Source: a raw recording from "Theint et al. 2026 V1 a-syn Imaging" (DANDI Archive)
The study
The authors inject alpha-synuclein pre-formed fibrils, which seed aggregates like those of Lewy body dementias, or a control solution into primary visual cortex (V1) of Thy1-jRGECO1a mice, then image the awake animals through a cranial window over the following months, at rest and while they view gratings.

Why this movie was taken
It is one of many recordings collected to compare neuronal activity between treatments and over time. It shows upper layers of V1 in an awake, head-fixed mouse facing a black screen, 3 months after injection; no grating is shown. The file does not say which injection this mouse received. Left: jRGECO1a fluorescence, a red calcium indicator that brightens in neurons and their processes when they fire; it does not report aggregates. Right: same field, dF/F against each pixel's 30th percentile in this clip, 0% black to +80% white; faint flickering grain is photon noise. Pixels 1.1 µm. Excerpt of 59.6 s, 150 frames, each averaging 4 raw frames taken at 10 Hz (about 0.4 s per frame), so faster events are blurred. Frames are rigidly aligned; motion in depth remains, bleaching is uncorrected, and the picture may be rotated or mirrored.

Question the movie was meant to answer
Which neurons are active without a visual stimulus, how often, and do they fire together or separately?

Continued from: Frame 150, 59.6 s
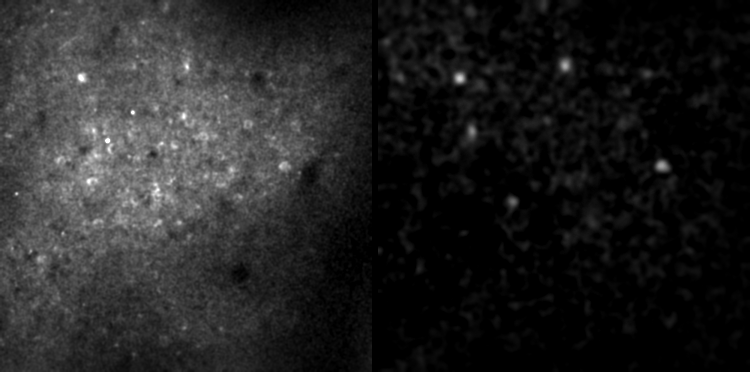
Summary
Upper-layer V1 pyramidal cells integrate recurrent, thalamic and brain-state input. Spiking admits calcium, jRGECO1a brightens, and in V1 of anaesthetised Thy1-jRGECO1a mice the signal halves in about 0.11 to 0.18 s [PMC6181368]. Without a grating, the network stayed active but sparse, with strong signals passing among small sets of scattered neurons.

About four somata were bright at 0.0 s, and the active set then changed repeatedly. Shared rises of somata and neuropil broke this pattern, most clearly at 10.4, 22.0, 46.4, 53.2 and 58.4 s, with smaller ones at 2.8, 28.0 and 42.4 s. Neuropil rose 15 to 27% above its usual level in the larger ones, yet many visible somata never flashed strongly. Lulls followed some of them, the longest at 23.2 to 24.8 s.

Cells recurred together. A loose trio was up at 13.6, 16.4 and 30.0 to 30.4 s, and eight of the eleven cells active at 46.4 s had been active at 22.0 s. The rises ended within one or two frames, at speeds normal for this indicator. Cell outlines kept their places and contrast, and steady puncta did not follow the neuropil, so movement or a brightness change is unlikely to be the main cause, though small depth shifts cannot be excluded.

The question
The movie answers this largely. Scattered pyramidal neurons are clearly active without a grating. Of 99 neurons that flashed clearly at least once, typically about four were active in a frame, none in the deepest lulls and nineteen at 22.0 s. A typical one of these cells had about four clear events in the minute, and the busiest eleven; these are calcium events, not spike counts, and weak spiking is missed.

They fire mostly separately, but not independently. The number active per frame varied about 2.4 times more than when each cell's timing was shuffled. Shared membership between 22.0 and 46.4 s far exceeded chance (eight against about three), and 58.4 s shared six cells with 22.0 s. A local group of three neighbours within these sets was correlated over the whole clip. At 53.2 s the neuropil rose just as broadly with none of those cells. What drives the shared rises is not recorded. The clip cannot show any effect of alpha-synuclein, since the treatment is unknown.

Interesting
1. A few neurons are unusually active and linked. The one bright at 0.0 and 59.6 s crossed a fixed level (30% above baseline) about 18 times, the most of all those followed (median 3). It often fired with the same central partner, as at 0.0, 26.0, 44.4 and 48.0 s. I am fairly sure of the pairing, unsure whether it lasts; tracking both cells over sessions would test this. In other mice, about half of spontaneous V1 ensembles persist for weeks [PMC8376248].

2. Neuropil and somatic output can diverge: neuropil rose about 11% at 17.2 s with one strong soma, and stayed at its usual level at 35.6 and 40.4 s while several somata flashed. In other V1 recordings too, neuropil shares a broad signal that single cells largely filter out [PMC5519560]. Distant axons or subthreshold-driven dendrites could carry it. Confidence is moderate; pupil, running and local field potential recordings would show what drives it.

3. A few small, sharp puncta stay bright without matching dF/F flashes. They could be indicator stored in lysosomes, known for jRGECO1a from other work [PMC4846379, PMC6181368], or autofluorescent lipofuscin. I am confident of their persistence, not their identity. Spectral imaging and post-mortem LAMP1 staining could distinguish these; they should not be read as aggregates.

